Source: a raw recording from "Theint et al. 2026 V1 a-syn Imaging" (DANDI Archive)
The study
Lewy body dementias involve alpha-synuclein aggregates in cortical neurons and impaired visual perception. The authors injected primary visual cortex (V1) of Thy1-jRGECO1a mice with alpha-synuclein pre-formed fibrils, which seed aggregates, or a control solution, and imaged the awake mice through a cranial window over the following months.

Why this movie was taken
It is one of many recordings of spontaneous or visually evoked activity, not chosen for what it shows. An awake, head-fixed mouse is filmed 2 months after injection; fibril or control is not stated. The field is in upper layers of V1. jRGECO1a brightens in neurons and their processes when they fire; it does not report aggregates. Left: fluorescence. Right: the same field as dF/F against each pixel's 30th percentile in this clip, black 0% to white +87%; faint flickering grain is photon noise. By protocol, gratings drifting in one of 8 directions were shown to the opposite eye for 1 s, with 3 s of gray between; onsets and directions are not in the file. This 59.6 s excerpt has 150 frames, 0.4 s apart, each averaging 4 raw frames (10 Hz). Frames were rigidly aligned; motion in depth remains, and bleaching is uncorrected. Stated pixel size 1.1 µm; orientation may be rotated or mirrored.

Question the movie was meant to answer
Which neurons in this V1 field change their calcium signal while gratings are shown, when, and by how much?

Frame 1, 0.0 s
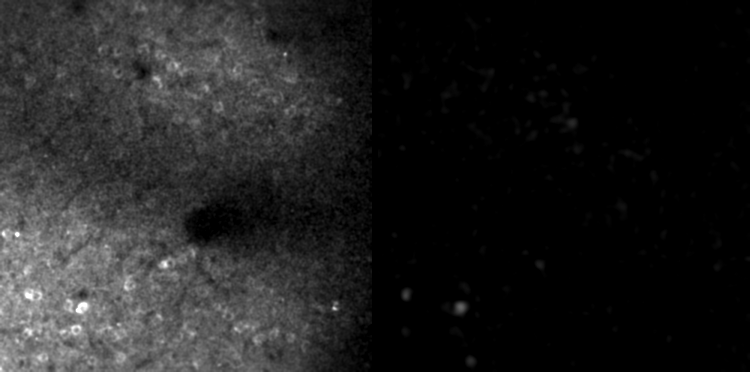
This is a patch of upper-layer visual cortex in an awake mouse, where Thy1-driven jRGECO1a is carried mainly by excitatory pyramidal neurons. Many somata appear as small rings because the sensor fills the cytoplasm and is largely kept out of the nucleus; the haze between them is neuropil, the mesh of dendrites and axons. The dark oval and the dim band crossing the field are probably a blood vessel and its shadow, so silence there may only mean poor signal.

When a neuron spikes, voltage-gated channels admit calcium, the sensor brightens, and the signal fades as calcium is cleared. In V1 of other Thy1-jRGECO1a mice it halves in about 110–180 ms once a grating response ends (PMC6181368), so at 0.4 s a frame a short burst can come and go almost within one frame. Drifting gratings drive V1 through retina and thalamus, and in mouse V1 many cells prefer particular orientations or directions, so each grating should recruit a sparse subset. The experiment asks which cells respond, and ultimately whether seeded alpha-synuclein alters this.

At this moment the network is mostly quiet. One soma in the brightly labelled group below the vessel stands roughly a third above its baseline, with two weaker neighbours and faint patches in the tissue across the vessel. These cells have probably fired recently, but one frame cannot show whether their calcium is rising or falling, or whether a grating is on.

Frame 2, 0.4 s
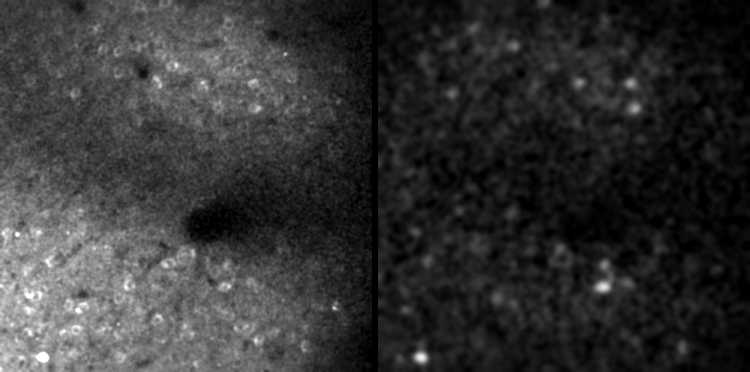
A scattered set of neurons now fires together, while the cells flagged earlier drop back. The soma at the lower edge of the brightly labelled region and one just below the dark vessel stand roughly 70 to 80% above baseline, and three or four somata across the vessel reach about half that or more. A jump within 0.4 s fits calcium entry during a short burst of spikes. Co-activation of separated cells among silent neighbours is what a grating would give in mouse V1, where preferences are largely intermixed with only weak local clustering (PMC4974656). Spontaneous activity could look the same.

The tissue between somata also rises, by about 7%, as expected if many dendrites and axons receive shared input. Several rings below the vessel look clearer, probably because their cytoplasm holds more calcium: fixed bright specks and the overall ring pattern show no jump in depth. The first bright soma falls from about a third above baseline to roughly half that or less, which is ordinary for this sensor once a cell stops spiking, so my reading that it had just fired stands.

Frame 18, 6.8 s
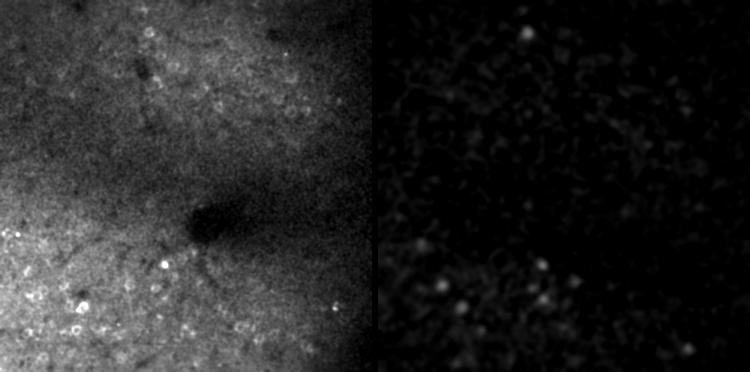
Activity passes from one sparse group of neurons to another while the neuropil swells and ebbs. The first broad rise crests at 0.8 s, when more neurons fire than at the start: the soma below the vessel and one across it both climb beyond +87%, and several others pass 40%. By 1.6 s the soma below the vessel is down to about a quarter above baseline, with a small residue at 2.4 s, as expected of a burst followed by calcium clearance.

Neuropil rises broadly again at 2.8–3.2 s and at 5.6 s, each time by about 10%, and the active somata change: at 2.4 s two cells below the vessel lead at about 70%. Across the vessel, one soma is active at 0.8 s and again at 2.8–3.6 s, with a weak interval between, probably a pause in its firing.

Now only a few somata below the vessel stand roughly 30% above baseline, with one across it, while the neuropil is near its floor, so shared input has probably ebbed. Turnover could reflect successive gratings recruiting differently tuned cells, or spontaneous firing; without onsets these cannot be separated here.

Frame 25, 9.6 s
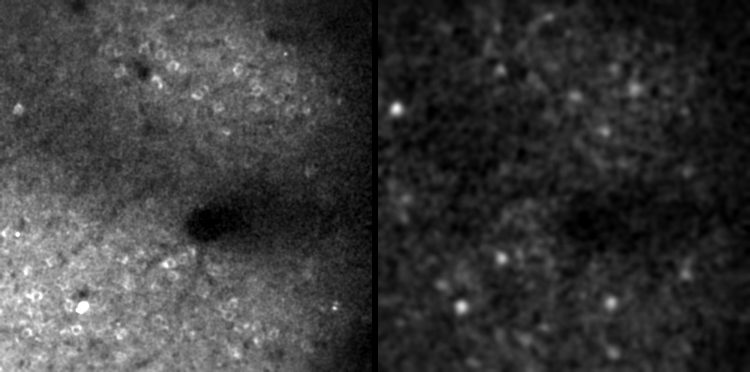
V1 switches from scattered single-cell firing to a broad, synchronous rise. After the 6.8 s group fades, only isolated neurons light up: one across the vessel at 8.0 s, gone by 8.8 s, and another at 9.2 s that is already fading now. Within the last 0.4 s, a soma at the far edge across the vessel and one in the brightly labelled group jump to roughly 75 to 80% above baseline. Two more below the vessel reach about 40 to 60% and several across it rise less, and the neuropil climbs by about 11% across most of the field.

Neuropil rising along with selected somata suggests shared input arriving in dendrites and axons, with only some cells driven to fire strongly. The raised neuropil noted at 5.6 s came 4.0 s earlier, matching the grating cycle, so a stimulus response is plausible, though two events cannot establish it. The vessel staying darker than the tissue argues against a uniform offset. Many rings across it stand out more, which calcium in active cells would produce without any change of focus.

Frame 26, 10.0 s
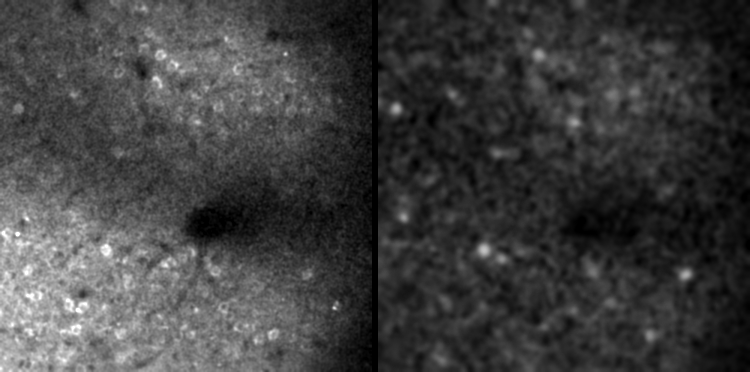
The active set changes almost completely within 0.4 s while the neuropil climbs to its highest level so far, about 14%, so shared input is still arriving as one group of neurons stops and another starts. The soma at the far edge across the vessel falls from about 80% to between 50 and 60%. The soma in the labelled group drops much further, from about 70% to below 20%. With a sensor that halves in 0.1–0.2 s in such mice, a cell that simply stopped spiking should fall that far in one frame, so the far-edge cell probably kept firing into this one.

Below the vessel, a soma absent at 9.2 s and weak at 9.6 s now stands above 60%, beside a fading neighbour that was bright a moment ago; another farther along rises to about half, and two across the vessel do the same. These have probably just fired. Such rapid handover among neurons within one raised period fits brief bursts that differ in timing from cell to cell.

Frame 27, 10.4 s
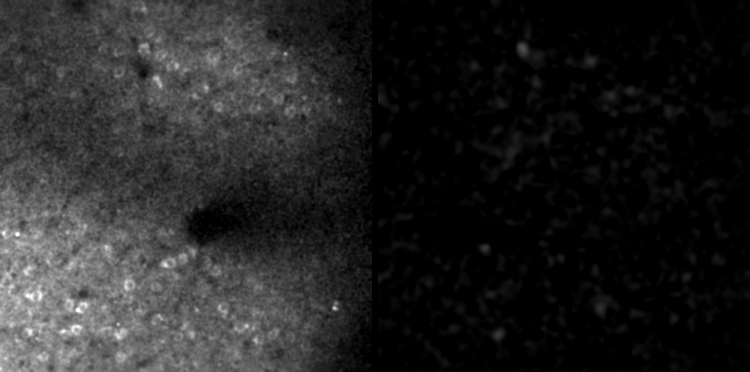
The field-wide rise ends abruptly, and the network falls silent together: neuropil that stood about 14% above baseline at 10.0 s is at its floor, and every soma active then is at or near its own baseline. Shared synaptic input has probably stopped within this frame. The speed is what the sensor allows, since a signal that halves in 0.1–0.2 s loses most of its height in 0.4 s.

The cell below the vessel falls from above 60% to below 20%, and the far-edge soma, which was fading, disappears. A few faint somata linger across the vessel, the clearest at perhaps 20–30%. Rings remain visible over both sides of the vessel, and the ring pattern and fixed bright specks are in focus as before, so the plane has not moved appreciably.

The new cells of 10.0 s therefore did not persist, which means short bursts. The silence is largely neural: a synchronized pause after a synchronized rise, as would follow a brief common drive, visual or internal.

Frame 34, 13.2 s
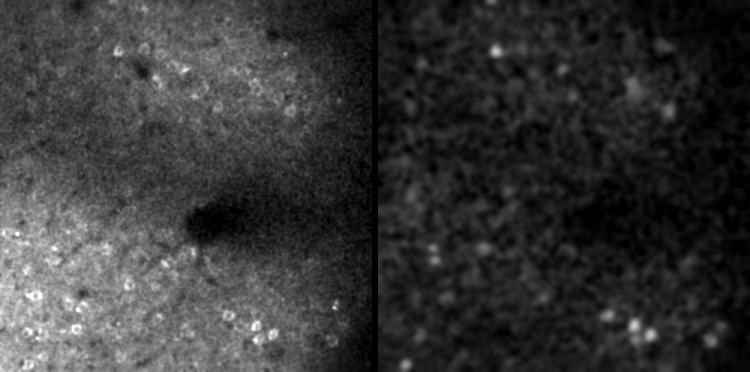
V1 goes from near-silence to another broad rise. One soma in the brightly labelled group flares to about 45% at 11.2 s and is back near baseline by 12.0 s; its ring is visible before and after, as expected of a brief burst followed by calcium clearance.

From the 12.4 s floor, neuropil climbs across the field at 12.8 s and a little further now, suggesting shared input reaching dendrites and axons. One soma near the lower edge leads, reaching about 75% at 12.8 s and still about 65% at 13.2 s, which probably means it kept spiking. Its immediate neighbour, weak at 12.8 s, has now joined at about 70%, along with a cell across the vessel and one at the far lower edge. These joiners follow the leader by one frame, so the shared drive recruits neurons in sequence, not all at once.

This rise begins 3.2 s after the one at 9.6 s, not 4.0 s. So broad neuropil rises are not each tied to a grating; spontaneous or arousal-related input probably contributes.

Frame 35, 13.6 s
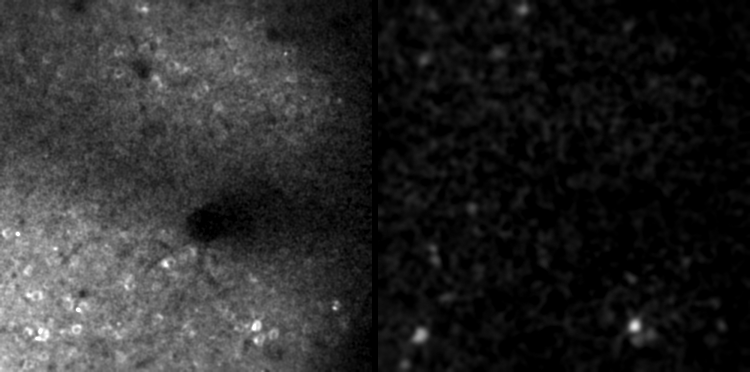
The broad rise lasts less than a second, and two focal neurons outlast it. Neuropil drops from about 9% to 2% in 0.4 s, so shared input has probably stopped, and the sensor is quick enough to follow that fall.

Near the lower edge, firing passes between neighbours. The soma that led the rise falls from about 65% to a quarter above baseline, as calcium clears. The cell beside it, which joined one frame later, climbs to around 80%, probably because it went on spiking after its neighbour stopped. Nearby cells raised at 13.2 s dim together with the bright cell across the vessel.

In the brightly labelled group, a soma about a third above baseline at 13.2 s rises to roughly 55%. It keeps gaining calcium while the neuropil empties, so its firing is probably driven by inputs of its own rather than by the shared rise.

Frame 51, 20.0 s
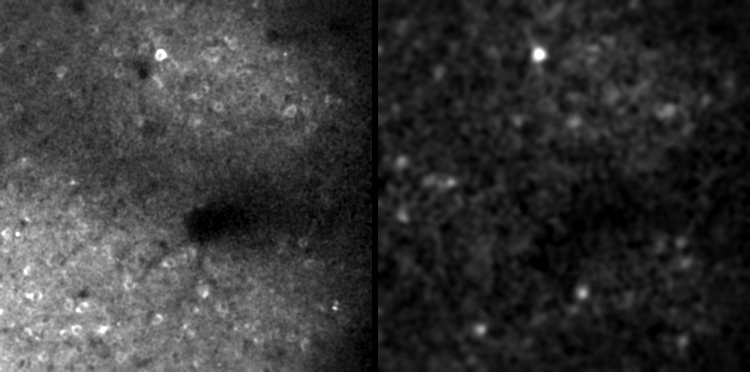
V1 alternates between near-silence and broad rises, with different neurons firing strongly each time. Both cells that outlasted the last rise are near baseline by 14.4 s; one returns weakly at 14.8 s, a small second burst. A broad rise follows at 15.2 s with only weak somata, and then at 15.6 s, as the neuropil falls, one soma across the vessel exceeds 80%, so strong firing does not require field-wide input.

Neuropil is up again from 16.4 to 17.2 s, when two somata at the far edge and one below the vessel are active. Activity ebbs to its lowest at 18.8 s, although many rings remain visible. At 19.2 s one soma across the vessel goes beyond +87% with the neuropil still low, and is fading by 19.6 s.

Now the neuropil is raised by about 9%, and another soma across the vessel passes the top of the scale from near baseline one frame earlier; faint streaks beside it may be its dendrites.

The larger rises since 5.6 s crest at about 10.0, 13.2, 15.2, 17.2 and 20.0 s. Such uneven intervals of 2 to 4.4 s suggest recurring shared drive that does not follow the 4.0 s grating cycle.

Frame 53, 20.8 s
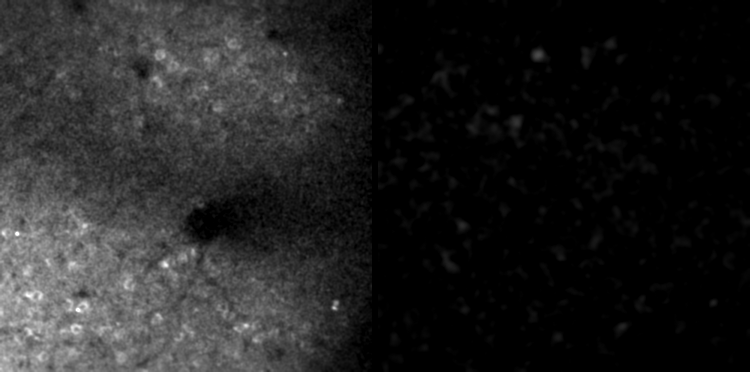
The broad rise drains away within 0.8 s, and the strongly firing neuron across the vessel outlasts it. Neuropil falls from about 9% to 3% by 20.4 s and reaches its floor now, while that soma is still beyond the top of the scale at 20.4 s. With a sensor this quick, it most likely kept spiking after shared input ebbed, though an early decay could be hidden above the +87% limit. The faint streaks beside it are lost first, which would fit thin dendrites clearing calcium faster than the soma.

The soma now stands at only about a quarter above baseline, its ring dimmer but still in place, so firing has stopped and its calcium is being cleared. Below the vessel, the two brighter somata drop from about half to a fifth by 20.4 s and then vanish, the same course of burst and clearance on a smaller scale.

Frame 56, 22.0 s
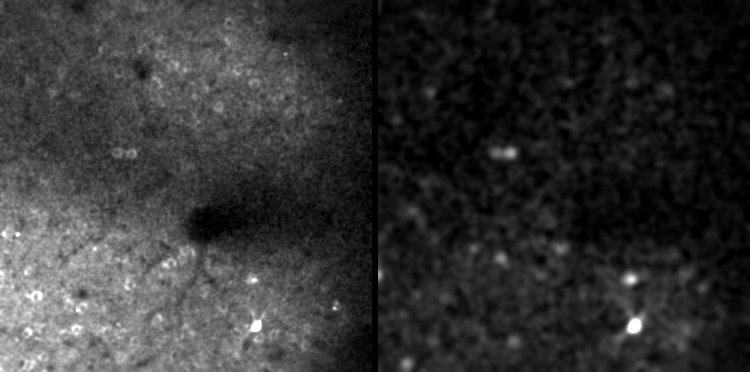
V1 leaves near-silence for another broad rise, and one neuron below the vessel fires far more strongly than the rest. Hardly any soma is raised at 21.2 s. At 21.6 s two neighbours start together as the neuropil begins to climb. One goes from a little over half to above 80%; the other jumps from about 40% to beyond +87%. This second neuron is the one that reached 80% at 13.6 s, so the same cell is recruited again by a later rise.

Its soma shines as a filled body with short processes, probably proximal dendrites. Soma and processes brightening together fits a burst of spikes, with back-propagating action potentials opening dendritic calcium channels. Paired somata in the vessel's shadow rise together over two frames to between about 35 and 60%; their rings emerge as their calcium does, so they probably fired too.

This rise starts less than 2 s after the last one crested, so the two cannot both be onset responses to successive gratings.

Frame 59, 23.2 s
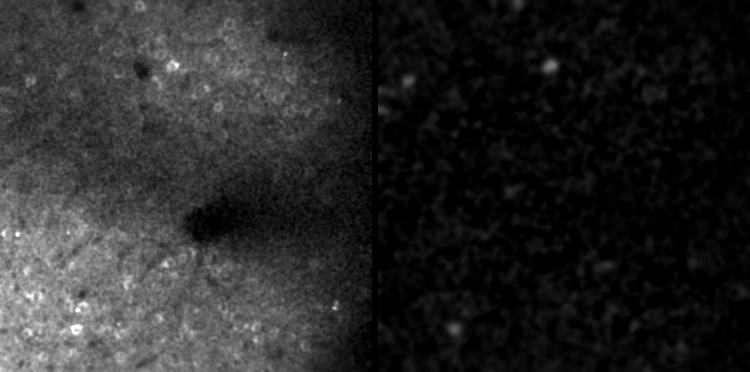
The broad rise peaks at 22.4 s and is nearly gone by now, leaving a few isolated neurons active. Neuropil climbs to about 10% across most of the field at 22.4 s, when the strongest neuron below the vessel is already past its most intense moment: its processes are gone, while its soma is still near the top of the scale. The soma then falls to about a quarter and to 13%. Its burst therefore seems to precede the peak of shared activity, and the loss of the processes first fits thin dendrites clearing calcium before the soma.

Neuropil drops to under half its peak by 22.8 s and close to its floor now, as shared input ends. One of the paired somata in the vessel's shadow holds about half at 22.4 s before fading to a residue, a course that fits continued firing followed by clearance.

Across the vessel, one soma reaches about 40% at 22.8 s and holds it now while neuropil falls, from a ring that was already clear, which favours firing of its own. A cell in the labelled group rises less.

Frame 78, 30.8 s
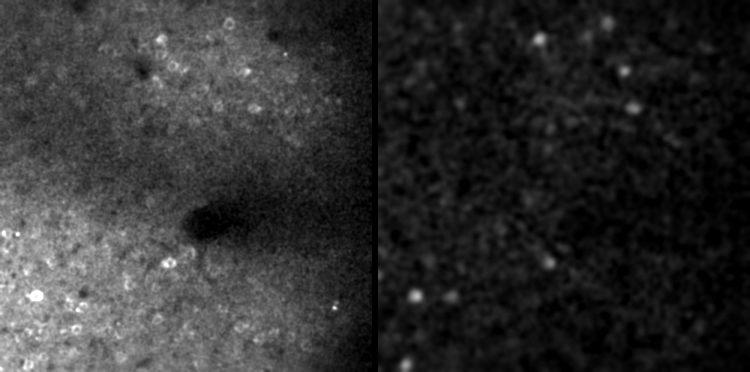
V1 passes through one long, uneven rise, ebbs to near-silence, and starts another with mostly different neurons. By 24.4 s neuropil has left its floor and two somata below the vessel fire; the one nearer the lower edge goes beyond +87% at 24.8 s and sits in a local halo, probably its own dendrites, nearby active processes or out-of-focus cells. By 25.6 s it is quiet, while several cells across the vessel and others below are active, and neuropil stays up until 27.2 s with the strongest cells at 26.0–26.4 s at the far edges across the vessel. Shared input can thus last some three seconds while the firing cells change. Only isolated somata stand out at 27.2 and 28.4 s, and at 29.2–29.6 s almost none do, although many rings remain visible, so the quiet is probably largely neural.

Now neuropil is raised by about 6%. A soma in the labelled group is a bright filled body, having risen from a plain ring at 30.4 s, which favours spiking. The lower-edge cell in that group, strong at 25.2–25.6 s, is active again, so some neurons do rejoin; shared tuning could explain this. Below the vessel, another soma brightens with a faint streak, possibly a dendrite.

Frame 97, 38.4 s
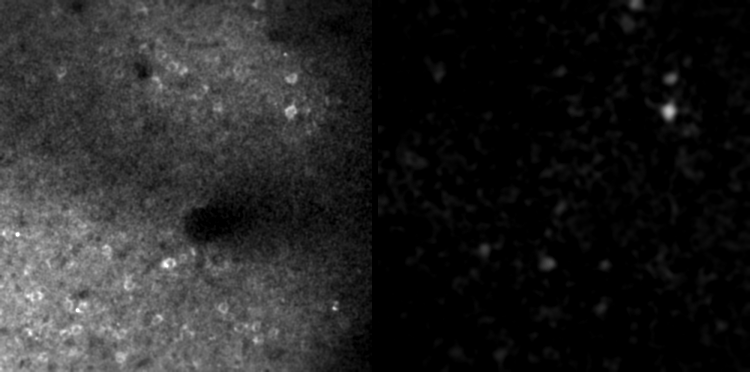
V1 fires through two more broad rises and ends in sparse activity. The rise of 30.8 s lasts to 31.6 s, when two somata across the vessel go beyond +87%; by 32.0 s neuropil is at its floor and both are falling through about 40%, as calcium clears after firing stops. The bright soma in the labelled group has by then faded to visible rings.

After about two seconds of weak activity, one of the strongest rises so far builds from 34.8 s. At 35.2 s neuropil is up by about 9% and some ten somata are active, one below the vessel beyond +87% with its own ring plain. It has drained by 36.0 s, but neuropil rises again at 36.4 s with other cells: a soma on the far side of the group below the vessel stays near or beyond +87% at 36.4–36.8 s and is still strong at 37.2 s, so it probably kept spiking through this period.

Now neuropil is low, but one soma across the vessel is a bright filled body with a faint process, close beside a cell that was beyond +87% at 37.6 s. It had begun to rise by 38.0 s, so it probably fired as its neighbour's calcium cleared. The cell below the vessel active at 30.8 s returns weakly.

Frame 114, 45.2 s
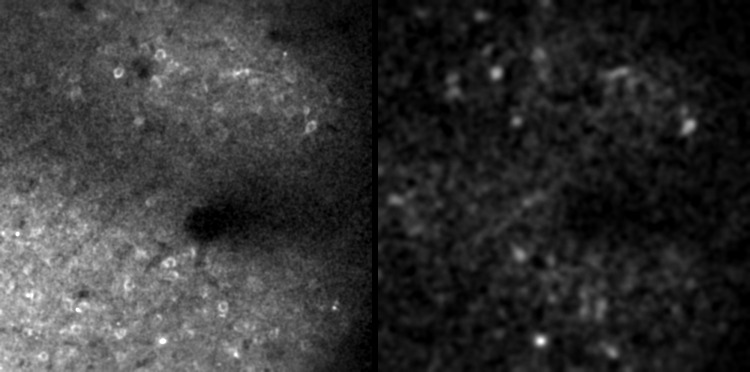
V1 moves through sparse firing into near-silence, then another broad rise. The strong soma across the vessel fades over 0.8 s, from about 65% to 40% to 10%, as expected of calcium clearance. In the vessel's shadow a soma, weakly raised at 38.8 s, goes beyond +87% at 39.2–39.6 s and then sinks through about half at 40.0 s to a quarter at 40.4 s, its ring still visible: a clear burst followed by clearance. A lower-edge soma fires with it at 39.2 s.

The cell just below the vessel that led the first seconds of the clip fires again. It rises to above half at 40.4 s, pauses near 45%, then climbs beyond +87% at 41.6 s and is near baseline by 42.8 s with its ring still present, which suggests two bursts and then clearance.

By 44.0 s neuropil is at its floor and only one lower-edge soma is active. Now neuropil is raised broadly while the vessel stays darker, suggesting shared input. The lower-edge soma that fired at 39.2 s fires strongly again, and several cells across the vessel rise to about half. A faint line crossing the vessel's shadow may be an active dendrite or axon.

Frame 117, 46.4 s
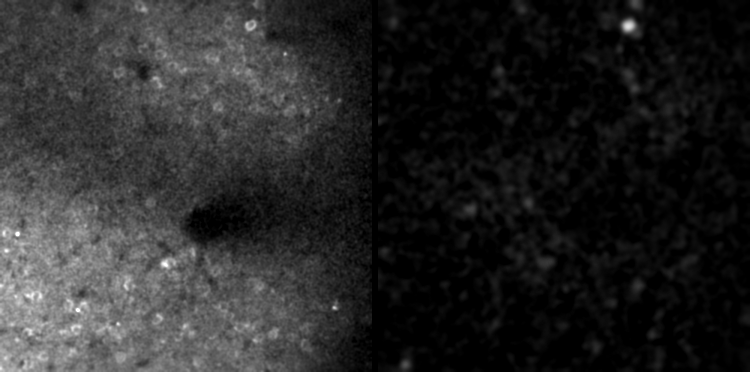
V1's broad rise holds for about a second and then ends quickly, leaving one neuron strongly active. Neuropil stays at 6 to 7% from 45.2 through 46.0 s and falls to about 2% only now, so shared input was probably sustained and then stopped, and was not waning throughout.

The lower-edge soma steps from near the top of the scale to about half, then to a residue, then to nothing, even while neuropil remains raised. Its burst therefore ended well before the shared drive did, and its calcium cleared on its own schedule. Across the vessel, one soma holds about 60% at 45.6 s and then drops to about a fifth by 46.0 s, as expected when spiking stops with a sensor this quick.

At the far edge across the vessel, a soma jumps to about 70% at 46.0 s and is still there, or slightly higher, as neuropil falls. This probably means continued firing. Its small bright neighbour loses most of its signal within 0.4 s. The line across the vessel's shadow fades too, its identity unresolved.

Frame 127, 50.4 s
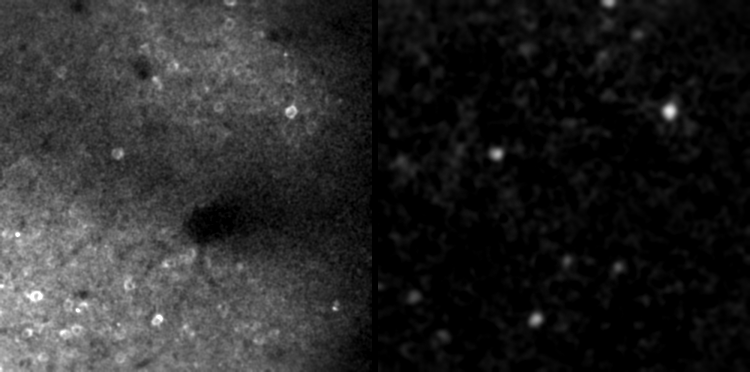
V1 sustains sparse firing well beyond the brief broad rise that opened it. Neuropil is raised at 47.2 s but near its floor by 47.6 s, whereas the soma just below the vessel stays bright from 47.2 to 48.0 s, still stands above half at 48.4 s and is a residue by 48.8 s. A soma across the vessel follows almost the same course, and a lower-edge soma is active for the first second. Their rings outlast the signal, so sustained spiking followed by calcium clearance fits well, and cells far apart can share it.

Others then take over. One in the labelled group is raised from 48.0 s and strongest at 49.6 s; another nearer the lower edge joins abruptly at 49.2 s. Both are strong at 49.6 s while neuropil is at its floor. By now the first has dropped to about a quarter, its ring still clear, while the second remains near half, so it probably spiked longer.

Two more somata are bright now, one across the vessel near 80% and one in its shadow near 60%. Both were already raised weakly at 50.0 s, so they are probably firing.

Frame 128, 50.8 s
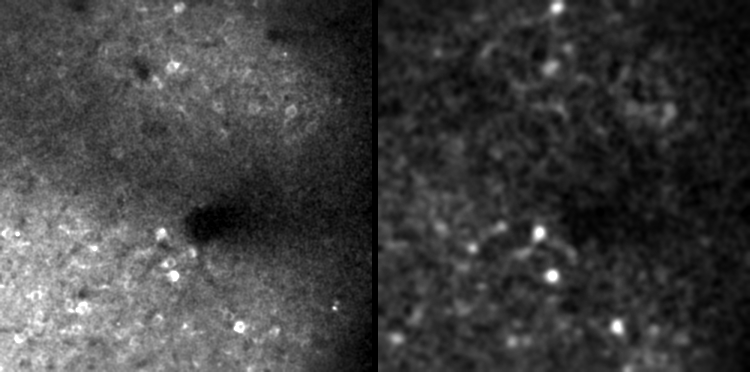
V1 enters another broad rise with an almost entirely new set of active neurons. Neuropil climbs from near its floor to about 13% across most of the field within 0.4 s while the vessel stays darker, as shared input to dendrites and axons would produce. Two somata below the vessel, one nearer the lower edge and one at the far edge jump to the top of the scale, and several others, including one across the vessel, reach about half. Curved streaks beside the soma nearest the vessel are probably active dendrites, its own or a neighbour's. So many strong onsets in one frame point to a common drive.

The outgoing cells are clearing calcium. The lower-edge soma falls from about half to a quarter, the one in the vessel's shadow from about 60% to 30%, and the other newcomer, across the vessel, from about 80% to 40%. All three lose roughly half their signal together, as expected if each stopped spiking at about the same moment the new set began. Their outlines dim with their calcium, so my reading that the shadow soma fired stands.

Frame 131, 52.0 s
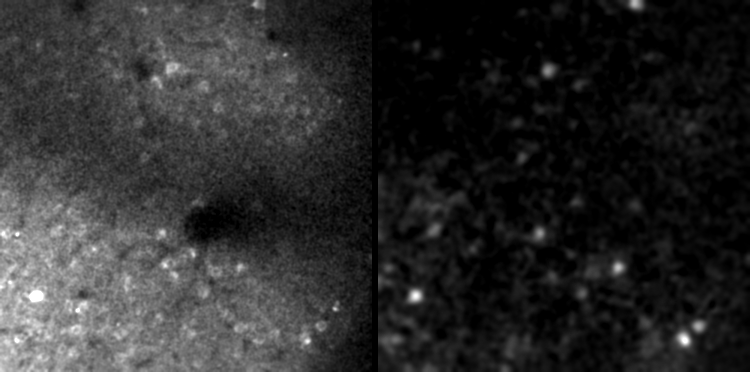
V1's broad rise peaks at 51.2 s, the largest of the clip so far, with neuropil up by almost a fifth and many more somata bright at once, then eases by 51.6 s and is down to about a quarter of its peak now. The fall is what waning shared input and calcium clearance would give.

The two somata nearest the vessel stay beyond the top of the scale through 51.6 s, so they probably kept spiking for more than a second. The nearer one is now around half and its neighbour about a quarter; a difference this size only requires that one stopped slightly earlier. The nearby curved streaks have broken up and vanished, probably from dendritic clearance.

Across the vessel, one soma goes from about half to beyond the top and back to about half, its ring still visible, favouring a brief burst.

Other neurons are strongest now, as neuropil drains: one in the labelled group, which also fired at 49.6 s, and two near the far lower edge, one of them already partly raised at 51.2 s. Their firing outlasts or follows the shared drive.

